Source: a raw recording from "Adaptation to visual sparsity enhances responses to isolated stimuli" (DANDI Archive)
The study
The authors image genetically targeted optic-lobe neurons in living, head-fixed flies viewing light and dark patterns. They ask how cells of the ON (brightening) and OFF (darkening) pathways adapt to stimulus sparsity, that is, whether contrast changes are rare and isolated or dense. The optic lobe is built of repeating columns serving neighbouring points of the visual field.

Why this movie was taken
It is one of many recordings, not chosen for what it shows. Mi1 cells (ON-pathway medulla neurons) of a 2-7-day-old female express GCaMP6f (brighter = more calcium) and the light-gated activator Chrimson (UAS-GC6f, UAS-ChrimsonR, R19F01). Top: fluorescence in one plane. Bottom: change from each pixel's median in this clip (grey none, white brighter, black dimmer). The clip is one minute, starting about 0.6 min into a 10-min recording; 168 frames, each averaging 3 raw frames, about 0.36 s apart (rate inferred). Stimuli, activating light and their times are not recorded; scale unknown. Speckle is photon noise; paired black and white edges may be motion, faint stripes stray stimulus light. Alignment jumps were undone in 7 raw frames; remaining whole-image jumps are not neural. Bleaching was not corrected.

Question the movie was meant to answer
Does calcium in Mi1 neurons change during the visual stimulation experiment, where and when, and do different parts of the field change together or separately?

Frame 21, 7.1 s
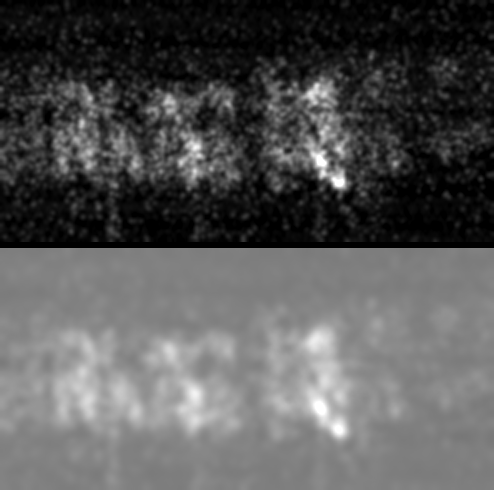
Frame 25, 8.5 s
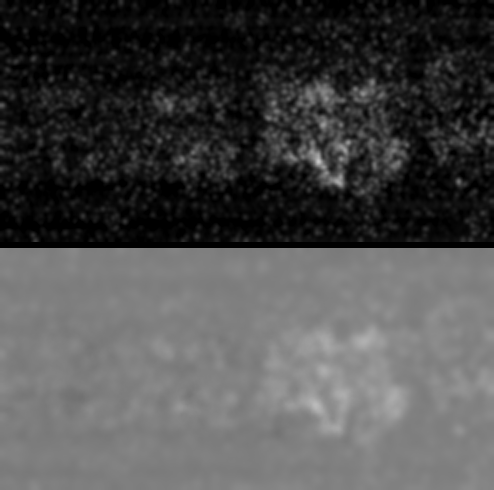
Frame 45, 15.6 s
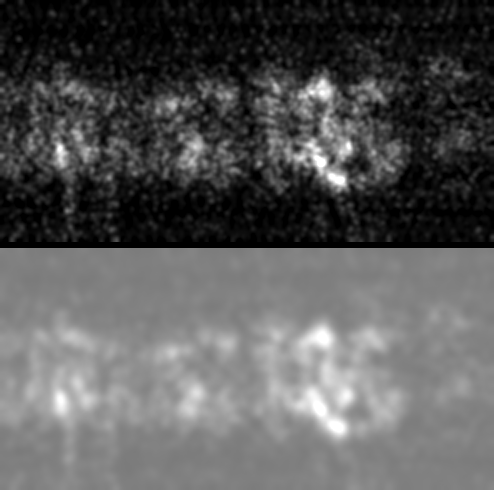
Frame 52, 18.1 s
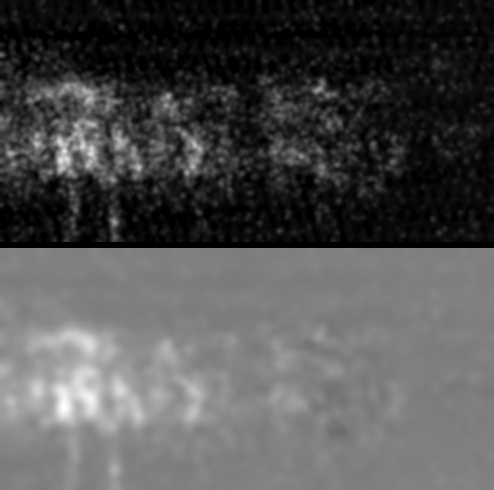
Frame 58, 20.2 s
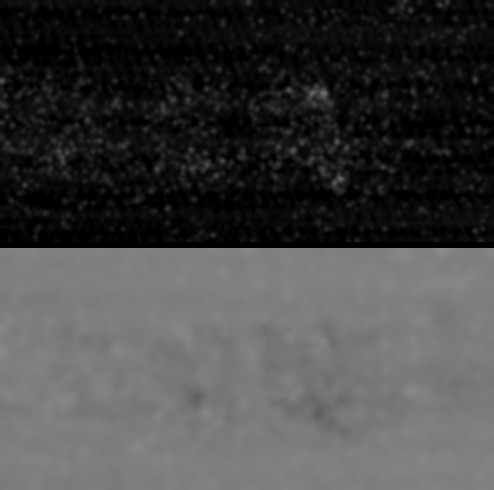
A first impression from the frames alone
One Mi1 cell fires alone just before two population events, and neither solo event repeats at the 39 s lag. The oblique cell is active while its neighbours are quiet at 6.4 s, and it alone dominates its cluster at 54.0 s. At the matched phase of the other cycle it is below median (45.4 s) or only faintly visible with its cluster (14.9 s). Waves and bursts around these times repeat within a frame. The same cell therefore seems to receive, or generate, drive that its neighbours do not. Stronger Chrimson or GCaMP expression, a receptive field offset from its neighbours', or spontaneous activity could each explain it.

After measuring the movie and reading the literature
One fly neuron sometimes fires ahead of neighbours
In one fly, a bright visual neuron twice lit up about a third of a second before its neighbours joined a shared response and did not lead in the same way when the activity pattern came round again, but other cells also show brief local activity and the cause is untested.

The decisive tests (stimulus and light log, all cycles of the recording, darkness, no Chrimson in this cell) cannot be run here, and the Chrimson comparison that can be run leans against a purely ordinary reading.

Mi1 neurons sit one per column, so neighbours should respond in order as a pattern sweeps past. In this clip activity repeats every 110 frames (r=0.87), and in the first wave most columns keep that lag to about 0.2 frame.

One oblique cell departs from this. It has three clear solo events, at frames 19, 34 and 153; none repeats at the exact lag, and one (153) is matched if one frame is allowed. At 19 it is at 0.58 of its range, neighbours 0.31 and 0.14, and at partner frame 129 it is at 0.13. Tuft and lower arbor brighten together, with the same shape at 19 and 153 (r=0.84). The signal is real. At the wave its onset is 1.0-1.6 frames earlier on the first pass, more than other reliable columns; at the burst its 0.1-0.7-frame lead is no larger than shifts elsewhere.

The first reader's claim is thus narrowed. 'Alone' lasts one frame, one of the two leads is within a frame of its partner, and the frame-34 event falls in a quiet period. Other regions have poorly matched local events: left column 145-146, far right 151; the middle cluster fires alone at 100-101 with no partner phase. Frame 164 is a population response with no partner.

Across flies the picture is mixed. Strict local events number 11 here, 9 in Chrimson fly 3875, 0 in Chrimson fly 3847 and 2 in each of three Chrimson-free flies. Two of the latter follow the same sequence (r=0.87). Chrimson or expression level may matter, but the two active clips are also the dimmest and sparsest, and one Chrimson fly is quiet. By eye, 3779 has a column lit just before its wave.

The best-supported account (inference, about 0.5) is column-local activity riding on a repeatable visual response, noticed in a bright cell. Rivals are a stimulus that differs between passes (0.2), supported by weak recurrences at lags of 112-114, and Chrimson (0.13). Retinal movement, reported in PMC10103069, should have moved neighbouring columns too.

Frame averaging could contribute to the burst lead but not the wave lead. The source abstract does not report this; the full paper was not found. What remains new is one cell's unmatched lead, seen once clearly, cause untested.

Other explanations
1. Stimulus not identical on the two passes (e.g. random sparse elements). For: study used sparse stimuli; local events at lags 112-114; the unmatched response at 164. Against: 3876 is silent at matching times, though its receptive fields may differ. About 0.2.
2. Chrimson activation of a strongly expressing cell, or Chrimson-related excitability. For: abundant local events in 2 of 3 Chrimson clips (main included) and 0 of 3 Chrimson-free. Against: 3847 (Chrimson) has none by the strict count, though it is noisy (injected-event detection 0.70); main and 3875 are also the dimmest, sparsest clips, so labelling is confounded; light stripes at 19/129 and 36/146 recur without a matching oblique response. Light times unknown. About 0.13.
3. Retinal movement shifting receptive fields (PMC10103069). Against: columns on either side do not shift with the cell at the wave. About 0.07.
4. Brightness threshold only. Against: own-range scaling keeps the difference. It explains why this cell was noticed. About 0.03.
5. Motion, stripe or averaging artefact. Against: whole-cell shape, tissue gap beside the cluster at 1.6 raw units at 19 and -0.3 at 153 v 23 and 21 in the cell. About 0.02.
Remainder (about 0.05): none of these.

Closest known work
Nearest opened: PMC10103069 (passages). Same: fly visual neurons respond without a change on the screen, because the retina moves. Differs: LC14 and lobula-plate cells and shifts common to the eye. Left as new: single-column Mi1 events without a matching shift in neighbours, in one cell and untested as to cause.
PMC6823504 (passages): several Mi1 cells imaged as separate regions with ArcLight and iGluSnFR under stochastic light; no unmatched solo events in the passages read.
PMC13211874 (passages): Mi1 GCaMP6f flash responses, C2 feedback shapes gain and timing; no solo events in the passages read.
PMC7485980 (passages): serotonin changes L2 calcium, a possible state effect; different cell, bath-applied.
Other hits of checks were not opened.

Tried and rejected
Permissive local-event count (main 14, 3875 19, 3779 8, 3844 4, others 2) replaced by the strict one, because many were single-column, single-frame or wave edges; this weakened 'Chrimson not required', which I no longer claim. At quiet threshold 0.3 the strict counts are main 11, 3875 11, 3847 0, 3876 4, 3844 3, 3779 3.
Regression on other regions: oblique residuals at 34, 154, 20, 153 (z 3.7-4.4) do not stand out; other regions reach z 4-6.
Stray light as stimulus clock: row profiles correlate only 0.53 at lag 110; used loosely.
Common timing shift from eye movement: not seen.
'Process' sub-mask was empty, so the joining process was not measured.
Averaging and excerpting: each frame averages 3 raw frames (0.36 s), so 'alone for one frame' may be shorter and order within a frame is lost. The 110-frame lag holds to about 0.2 frame in most columns, so bin phase cannot make a 1-1.6-frame shift at the wave, but it could contribute to the 0.1-0.7-frame burst lead. Median subtraction and display scaling do not affect differences between passes. One plane hides out-of-plane neighbours. The one-minute excerpt gives two passes, so repeat frequency cannot be estimated. Which 7 raw frames had alignment undone is not recorded.

